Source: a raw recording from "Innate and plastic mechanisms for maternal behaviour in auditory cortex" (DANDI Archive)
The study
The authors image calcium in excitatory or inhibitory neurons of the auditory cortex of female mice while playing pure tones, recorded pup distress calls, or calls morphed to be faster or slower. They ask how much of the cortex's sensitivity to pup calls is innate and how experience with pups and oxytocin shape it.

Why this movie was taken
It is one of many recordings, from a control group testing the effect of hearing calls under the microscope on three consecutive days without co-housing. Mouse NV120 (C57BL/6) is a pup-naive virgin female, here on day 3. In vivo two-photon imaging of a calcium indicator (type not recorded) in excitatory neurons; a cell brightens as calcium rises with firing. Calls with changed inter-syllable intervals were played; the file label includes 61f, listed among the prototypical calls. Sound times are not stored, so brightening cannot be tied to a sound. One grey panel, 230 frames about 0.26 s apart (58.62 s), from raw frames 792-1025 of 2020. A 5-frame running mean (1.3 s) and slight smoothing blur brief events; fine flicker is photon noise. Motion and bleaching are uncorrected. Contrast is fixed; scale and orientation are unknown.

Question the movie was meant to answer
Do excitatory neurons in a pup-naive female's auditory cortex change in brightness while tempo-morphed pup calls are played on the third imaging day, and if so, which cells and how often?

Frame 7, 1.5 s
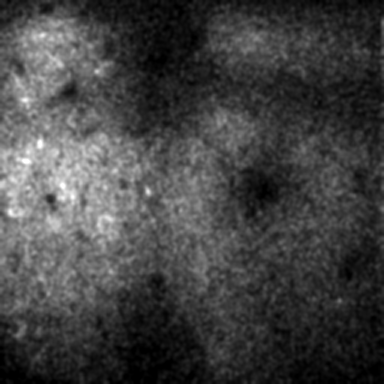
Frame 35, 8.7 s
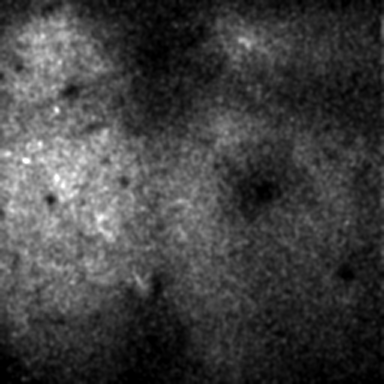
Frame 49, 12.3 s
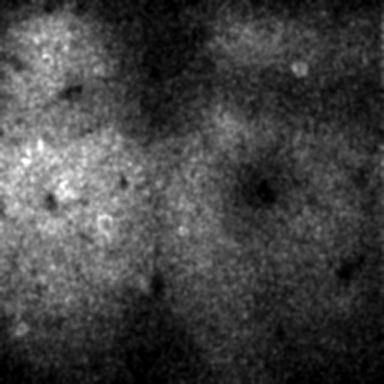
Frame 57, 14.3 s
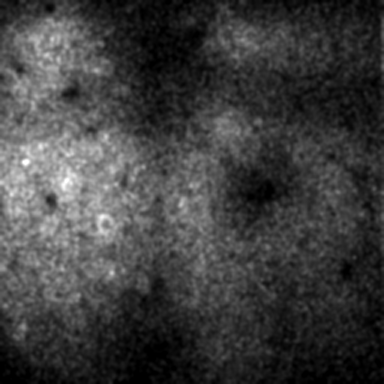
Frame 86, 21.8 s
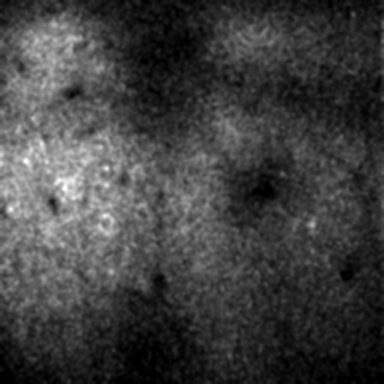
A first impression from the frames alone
Six network-wide neuropil surges about 10.2 s apart, with no sign of fading over a minute. Seen: peaks near 2.3, 12.8, 22.8, 33.2, 43.8 and 53.8 s, each about 6-8%, larger in some regions than others; the fifth is the largest, so they do not shrink with repetition. Established: neuropil signal sums many dendrites and axons, and cortical responses to repeated sounds often adapt. Inference: a repeated outside event, most simply the sound, drives the whole local network in a pup-naive female; varied morphs could prevent adaptation. A body twitch or arousal change locked to each sound would keep the same schedule.

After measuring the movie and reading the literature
Clock-timed surges are probably sound responses
In a mouse that has never cared for pups, six of six scheduled brightenings of the auditory cortex fall every 10.24 seconds, in step with the recording's own frame count, and the same timing is clear in 2 of 5 other movies, so they are probably ordinary responses to the played calls.

What could not be tested comes first. There is no playback log, silent recording or body video, so the cause of these surges is inferred. In three of five other movies the effect is not clear.

The observation holds. Six of six scheduled surges are present, at 2.05 to 53.76 s, each 5.8-7.7% above the median. Masking responsive cells hardly lowers them, 441 of 484 blocks rise, and sideways image movement does not follow them. At least five other brightenings are off schedule.

Imaging ran at 3.90625 Hz, so 40 frames last 10.24 s; the peaks fall at raw frames 2-5 modulo 40. File lengths of 2020 and 1220 fit 50 and 30 such trials plus 20 frames (inference). Carried over without refitting, this phase ranked first of 40 in two of five other movies, day 1 of the same mouse and another naive mouse. It ranked 3, 7 and 11 in the rest, with inconsistent trials. Joint p is 0.004, or 0.019 from the three other mice alone. Averaging over 5-7 frames can blur and shift peaks but cannot make a 40-frame period or align separate excerpts.

Scheduled surges share a regional pattern, strongest at the upper right; off-schedule ones do not. The rise scales with local baseline, which argues against an additive light leak. Auditory drive is the likeliest cause, but sound-triggered twitches, a known phenomenon, keep the same schedule and remain open. Onset is loose, from 1 frame before to 3 after each multiple of 40.

"No fading" is true only of these six trials (slope p = 0.79). The clip opens about 203 s into the recording, so early adaptation would be over. Nothing tests whether varied morphs prevent it.

One unexpected feature: the neuropil stayed steady while some cells changed, one answering the first three trials, two others from the fourth. Within this movie the chronological split stands out and off-phase windows do not reproduce it. It repeats in none of the other five movies, and the same score reaches 0.17 off phase in one of them. A change of call would explain it. The nearest paper opened reports differing ensembles for repeated sounds.

The source paper could not be opened; its abstract already reports call sensitivity in naive virgins. Sound-related neuropil signal is known and routinely subtracted. Verdict: a real, probably ordinary stimulus-locked response whose main use is to suggest the missing trial clock, which the raw file and log could confirm.

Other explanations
1. Twitch or arousal triggered by each sound (about 22% as main cause): same schedule; needs face or body video, not available. Against, weakly: shift r = -0.01; scheduled surges have a regional pattern that off-schedule brightenings lack. PMC13326863 reports sound-triggered whisking and different neural responses to sound-evoked and spontaneous whisking, so the pattern difference does not exclude it.
2. Spontaneous rhythm or vasomotion near 0.1 Hz (about 5%): needs silence, not available. Against: phase shared with 2 of 5 other movies. For: 3 of 5 not clear.
3. Motion or focus (<3%): shift model explains 6%; structure correlation between quiet windows flat at 0.81-0.82.
4. Trial-locked light leak, laser or rig signal (about 4%): a uniform additive leak was tested and came out against (rise scales with baseline, intercept 0.6 raw units). A trial-locked change of laser power would be multiplicative; it is opposed by regional differences and by single cells, but not formally excluded. The vessel shadow does not help: 1.4-14.2%.
5. Varied morphs preventing adaptation: cannot tell; no stimulus order, six late trials.

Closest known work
Nearest opened: PMC12685297 (passages): repeats of the same sound activate differing ensembles in mouse auditory cortex, with stimulus-specific adaptation; neuropil subtracted. Same: participating cells vary between presentations. Left as new: steady neuropil beside a block-wise change of cells, in 1 of 6 movies and with unknown sounds.
PMC7677212 (not openable; abstract only): same data; call responses in naive females.
PMC11538960 (opened, passages): two-photon responses to adult mouse calls in developing mice, 5 s interval; 70% of neuropil subtracted.
PMC7269667 (opened, passages): neuropil contamination changes apparent frequency tuning and can introduce tonotopic order, so sound-tuned neuropil is known; tones.
PMC5767681 (opened, passages): A1 responses to passively repeated tones habituate over days; not within a minute.
PMC13326863 (opened, passages): sounds trigger twitches; basis of rival 1.
PMC13321355 (opened, passages): says experienced but not naive virgins show time-locked pup-call activity in left A1, citing earlier work; this movie probably shows a time-locked population signal in a naive mouse, in line with the source abstract.
PMC9905016 (title and abstract only): sound-evoked visual-cortex activity predicted by body movement.

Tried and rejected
Free period search: prefers other periods in four of five other movies, so replaced by the fixed-phase test. Folded-profile correlation: template too smooth (r 0.9 at -11 frames in NV103). Vessel shadow as light-leak control: too variable (1.4-14.2%), replaced by rise-versus-baseline. Maps sharing one median baseline: repeated with local baseline; +8 frames also correlates (0.36), as expected from decay of the same response. Block-wise cell change sought in the other five movies: not found above their own off-phase windows. Comparing maps between days: planes differ (structure r 0.42). Session label: trial order not decodable.

